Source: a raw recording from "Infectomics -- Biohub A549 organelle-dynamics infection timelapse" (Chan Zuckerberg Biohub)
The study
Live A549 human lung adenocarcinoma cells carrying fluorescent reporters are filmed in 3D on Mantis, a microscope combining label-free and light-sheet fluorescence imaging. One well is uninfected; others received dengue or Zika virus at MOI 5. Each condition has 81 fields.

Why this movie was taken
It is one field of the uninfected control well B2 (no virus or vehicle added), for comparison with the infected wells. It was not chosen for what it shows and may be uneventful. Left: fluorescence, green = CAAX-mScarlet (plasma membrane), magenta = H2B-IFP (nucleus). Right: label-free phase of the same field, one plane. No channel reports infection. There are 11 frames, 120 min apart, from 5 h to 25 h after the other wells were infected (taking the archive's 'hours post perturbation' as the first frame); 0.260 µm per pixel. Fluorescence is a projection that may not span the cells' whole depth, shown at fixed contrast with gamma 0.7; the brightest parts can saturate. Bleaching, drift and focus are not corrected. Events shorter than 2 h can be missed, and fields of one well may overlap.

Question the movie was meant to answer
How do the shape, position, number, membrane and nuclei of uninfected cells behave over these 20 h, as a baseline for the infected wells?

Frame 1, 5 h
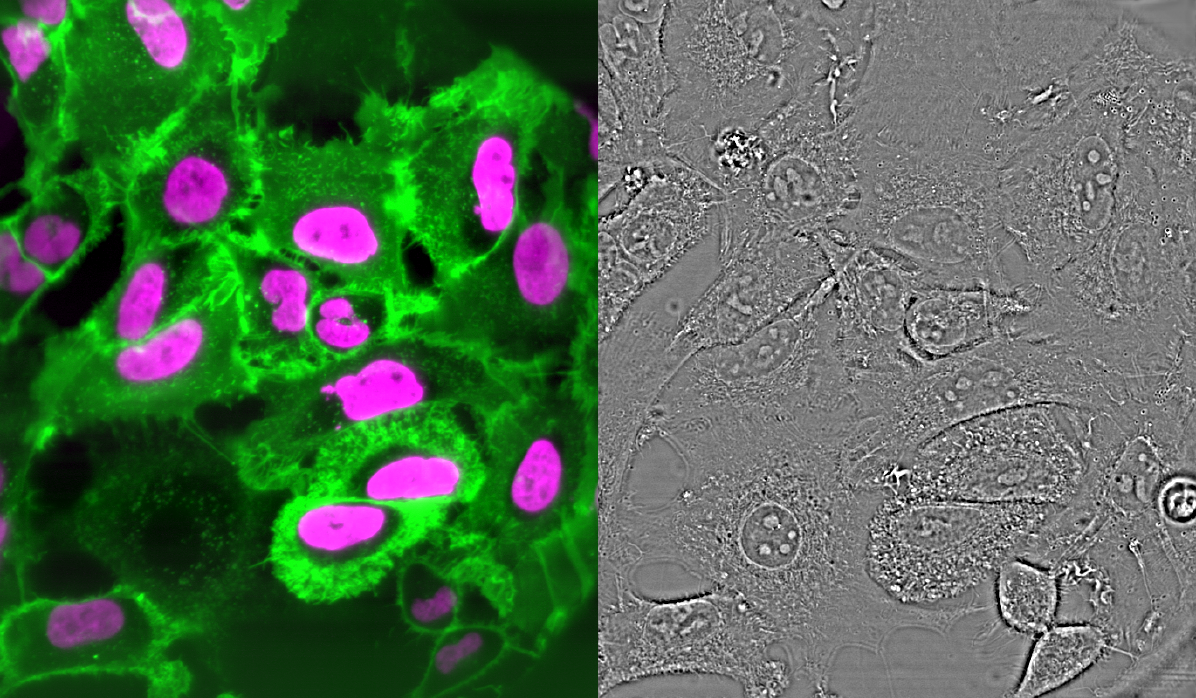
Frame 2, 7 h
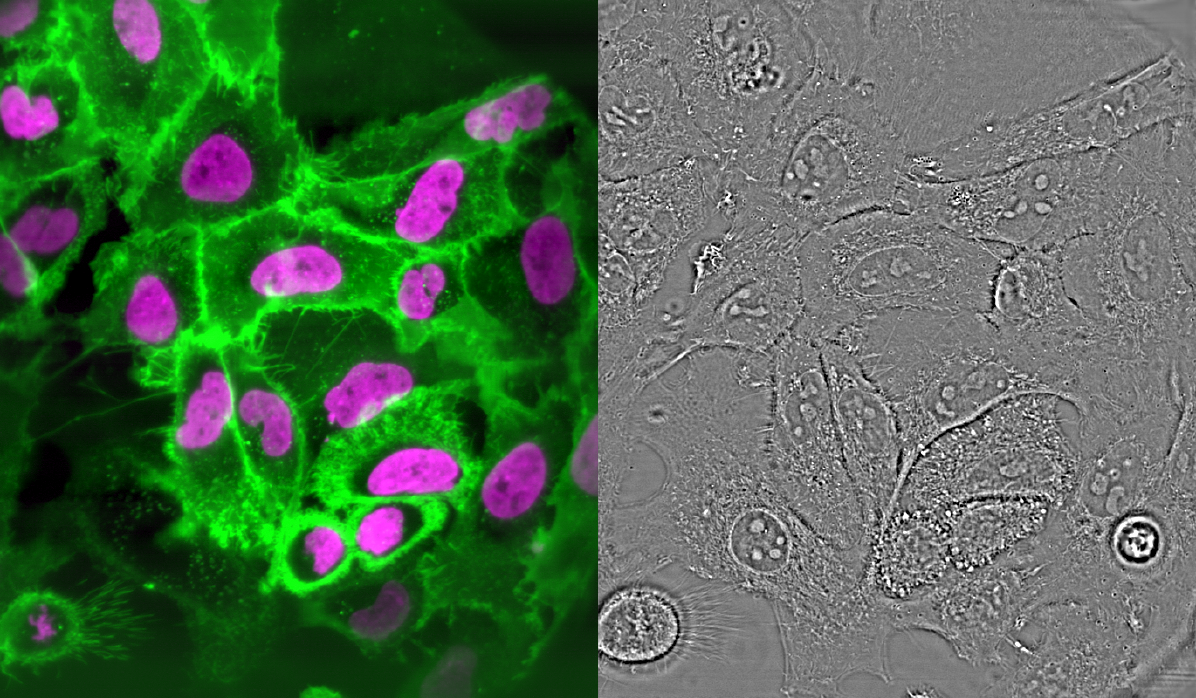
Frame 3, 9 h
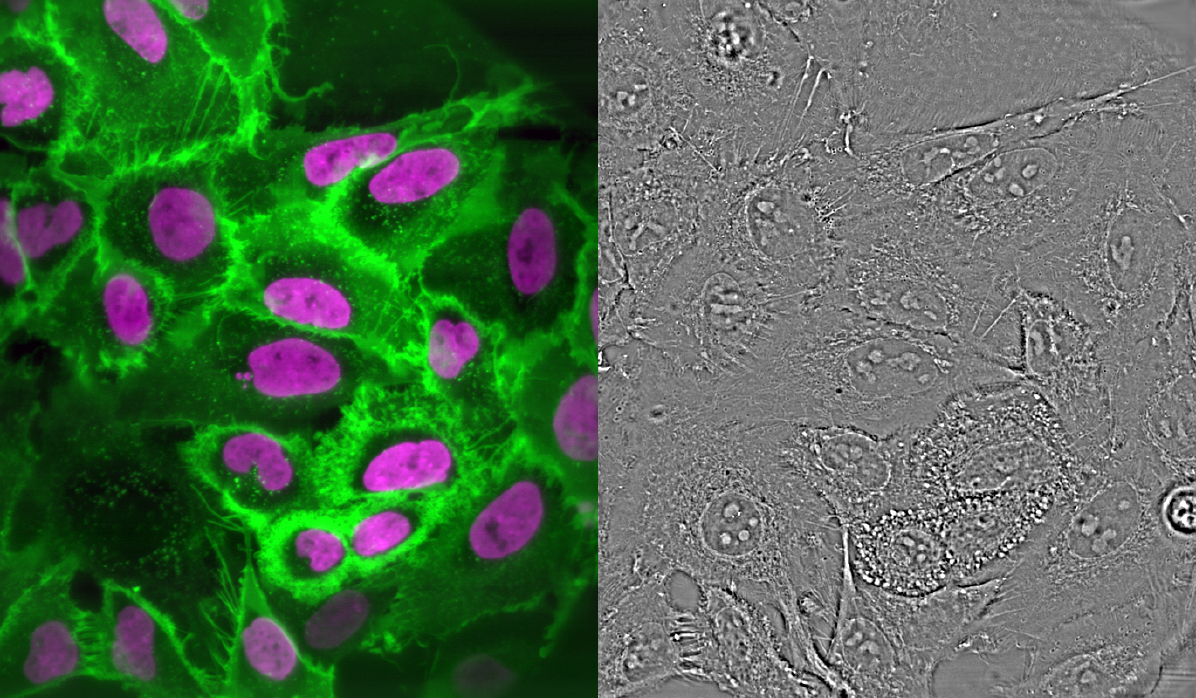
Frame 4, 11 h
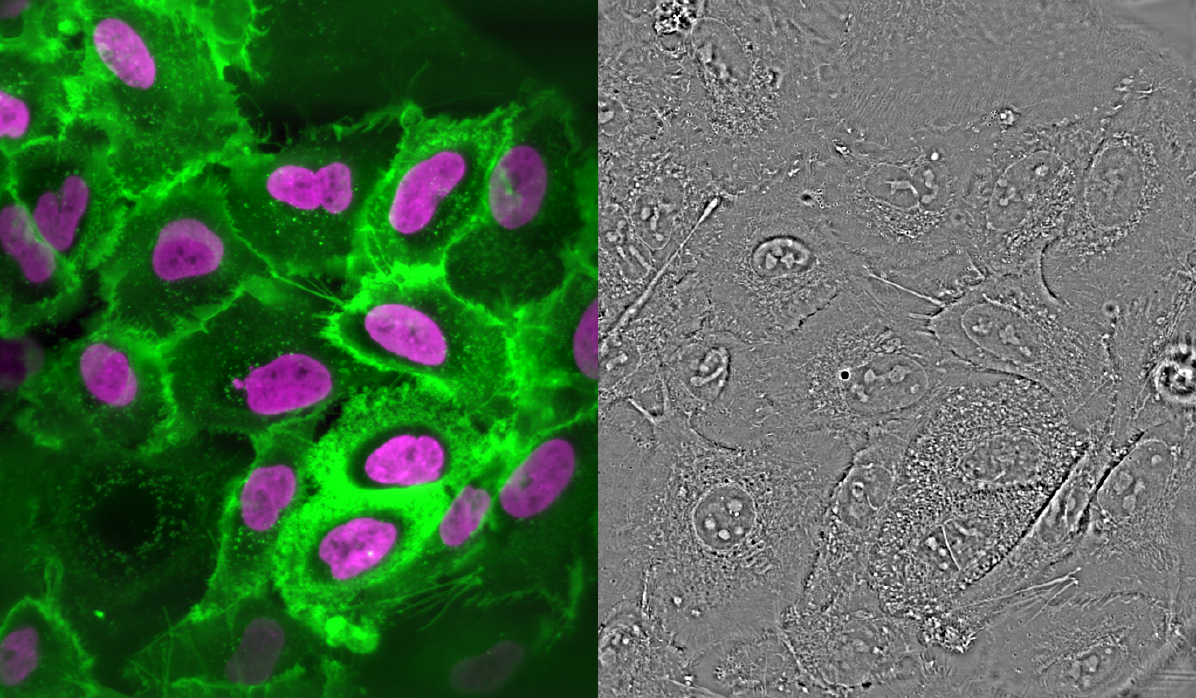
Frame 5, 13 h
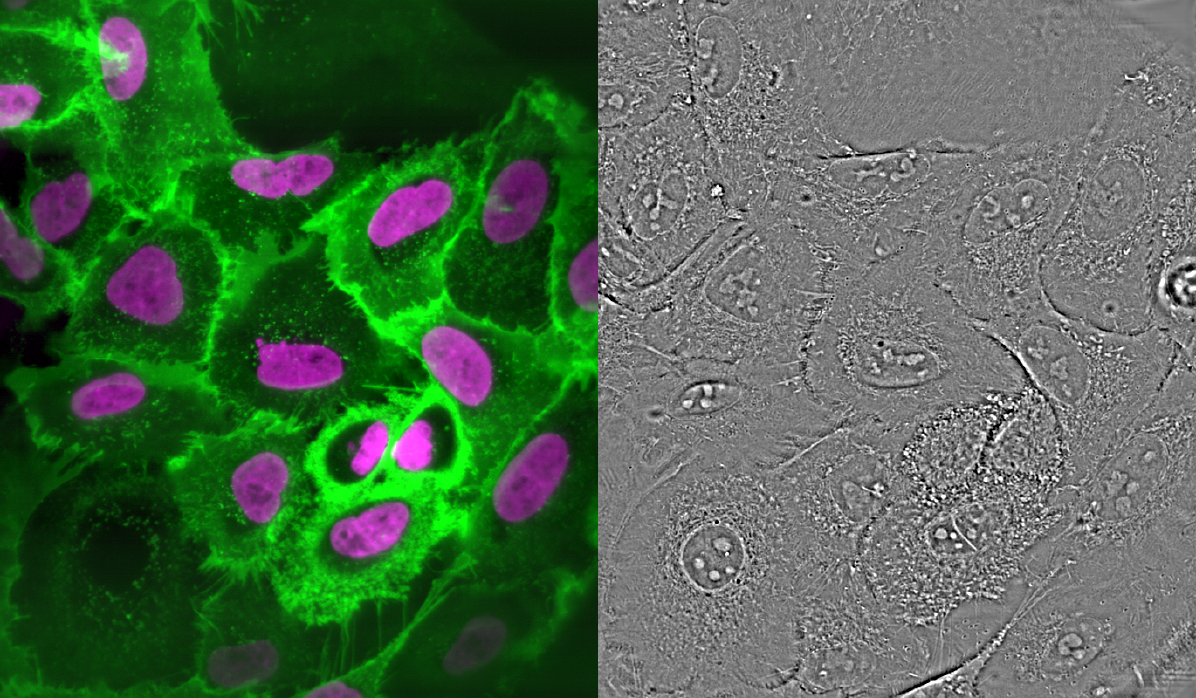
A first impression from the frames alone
A nucleus with fragments persists for about 16 h, divides, and leaves both daughters with abnormal chromatin bodies. Frames: small H2B bodies accompany one nucleus from 5 to 21 h; it becomes large and coarsely textured at 21 h; two nuclei follow at 23 h, and by 25 h one is deeply lobed with several small bodies and the other has a body lying apart. Established knowledge: micronuclear chromosomes can be missegregated again at the next mitosis. Inference: the defect was transmitted, and probably amplified, through mitosis. It is a lineage with the defect visible before and after division, which is rarely caught in an unperturbed control.

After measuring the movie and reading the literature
Cell with chromatin fragments divides into misshapen daughters
In one untreated lung cancer cell, a nucleus carried small pieces of chromatin for about 16 hours and then divided into two daughters with irregular nuclei and several small chromatin bodies, an outcome already described for dividing cells that carry micronuclei.

Three tests the strong claim needs cannot be run on these files: 3D stacks to prove the bodies are detached, tracking of the same chromatin through mitosis, and a set of fragment-bearing mothers. Only one such mother divided.

What is seen is one lineage. An uninfected A549 nucleus keeps small H2B bodies beside it in 9 of 9 frames, 5 to 21 h, not matching CAAX puncta. At 15 h one is about 3.4 µm away in projection; most touch the nucleus, so buds and micronuclei cannot be fully told apart. Between 21 and 23 h two nuclei replace it in place, with new membrane and unchanged total H2B (2110 against 2113), shared evenly. At 25 h one daughter is deeply lobed and the pair has five bodies at the middle threshold, against two at 21 h and two at 23 h.

The claim of transmission is untested and that of amplification is weak. The mother's bodies were compact, bright and shrinking before division; the daughters' detached bodies are pale. At two of three thresholds, 0 of 19 comparison divisions in the same well had more than one non-bridge body, which makes this pair unusual at 25 h. But at the most sensitive threshold and the first frame after division it is not the extreme: three other divisions score three or four, one of them mostly bridge pieces. Six of the 19 have one body at the middle threshold. Apparently clean mothers also give bridges in three of the four other B2 movies and deeply lobed daughters, including a neighbour in this field. Some comparison divisions were scored from one daughter or had no mother in view, and fields may overlap, so no rate or significance is claimed. Two other fragment-bearing nuclei never divided.

Projection could not have produced the lineage, but it can make blebs look free and change body counts as nuclei flatten. Two-hour sampling hid the mitosis. Bleaching and saturation affect the early intensities only.

Spontaneous chromosomal instability is the best explanation (about 70%); causation by the mother's own bodies about 40%; coincidence and early-G1 reshaping remain open.

There is no source paper. The nearest paper I opened, PMC2851613, already reports that micronucleated HeLa mothers more often give daughters with additional micronuclei, with disorders 'delivered to descendent cells and typically amplified', and that micronuclei differ in condensation by origin. PMC6505630 and PMC6679434 agree. What is left is one A549 example, useful mainly as a reminder that nuclear abnormality exists in the uninfected baseline.

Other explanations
1. Coincidence: a new segregation error unrelated to the mother's bodies (about 35%, overlapping the main explanation). For: apparently clean mothers here gave bridges (main M3; other2 A; other3 A; other4 B), lobed daughters (main M4; other4 D) and single bodies (main M3 at 13 h; other4 B). Against: at thresholds 0.15 and 0.25 none reached this pair's 25 h count.
2. Ordinary early-G1 reassembly explains part of the abnormality (about 25%; likely for lobing). For: lobing is common 2-4 h after division, and some daughters round up (other5 D and E). The film ends at 25 h. Against: it does not explain bodies 11-15 px from the nucleus at 25 h.
3. The 23 h pair came from another cell (under 5%). Against: position, conserved H2B, new membrane.
4. Apoptosis (about 5%). Against: cells stay spread, chromatin not condensed.
5. Projection or display. It could not create the lineage or the bodies, but it could make attached blebs look free, hide bodies over the nucleus, and change counts as nuclei flatten or focus shifts, so the 2-to-5 rise could be partly projection (about 20%).
6. Bleed-through, vesicles or noise (under 3%). Against: no overlap with CAAX puncta.

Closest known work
PMC2851613 (passages opened) is the nearest: HeLa H2B-GFP time-lapse. Micronuclei are stable for up to a cell cycle; micronucleated mothers more often give daughters with additional micronuclei; disorders are 'delivered to descendent cells and typically amplified'; bud-bearing mothers usually are not so affected. It also says bridge-derived micronuclei are condensed and lagging-chromatid ones relaxed, which could account for the bright mother bodies and pale daughter bodies here (inference). Differs: HeLa, mainly hydroxyurea with untreated controls, many cells, 10-20 min intervals. Figures not seen; the Fig. 7 caption describes this case.
PMC6505630 (passages opened): PtK1; most micronucleated cells missegregate at the next division, and in 41.5% of cases new micronuclei formed. Other species.
PMC6679434 (passages opened): HeLa; kinetochore-negative micronucleated cells made chromosome fragments at 73.7%, against 9.2% in micronucleus-free cells.
PMC6051344, PMC7502055, PMC9968706, PMC10307639 (search abstracts only, not opened): related fates of micronuclear chromatin.
Left as new: only one example in unperturbed A549 with a membrane marker.

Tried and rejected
A rigid threshold count missed attached bodies and was replaced by a top-hat measure, whose printout was truncated. The comparison was rerun on all listed divisions at three thresholds with a size limit, and my earlier claim of nine clean divisions is withdrawn in favour of 19 comparison divisions, not all proved clean-mother. That measure recovers the visible bodies here and misses some: the lower daughter's 24 px dot, and a faint dot by eye between the M6 daughters. Bridge pieces in other2 A and other4 B were excluded by eye.
H2B imbalance between daughters: tested, none found.
The fall then rise of relative H2B (1.18 to 1.71 of the field median) was not used as evidence of S phase, because the field's membership and bleaching change.
other2 D (multi-lobed cluster appearing between 11 and 13 h) was viewed in both channels: no division could be established, so it is neither a repeat nor a control.
Three divisions in the Zika movie had at most one body at 0.15; infection was not tested.

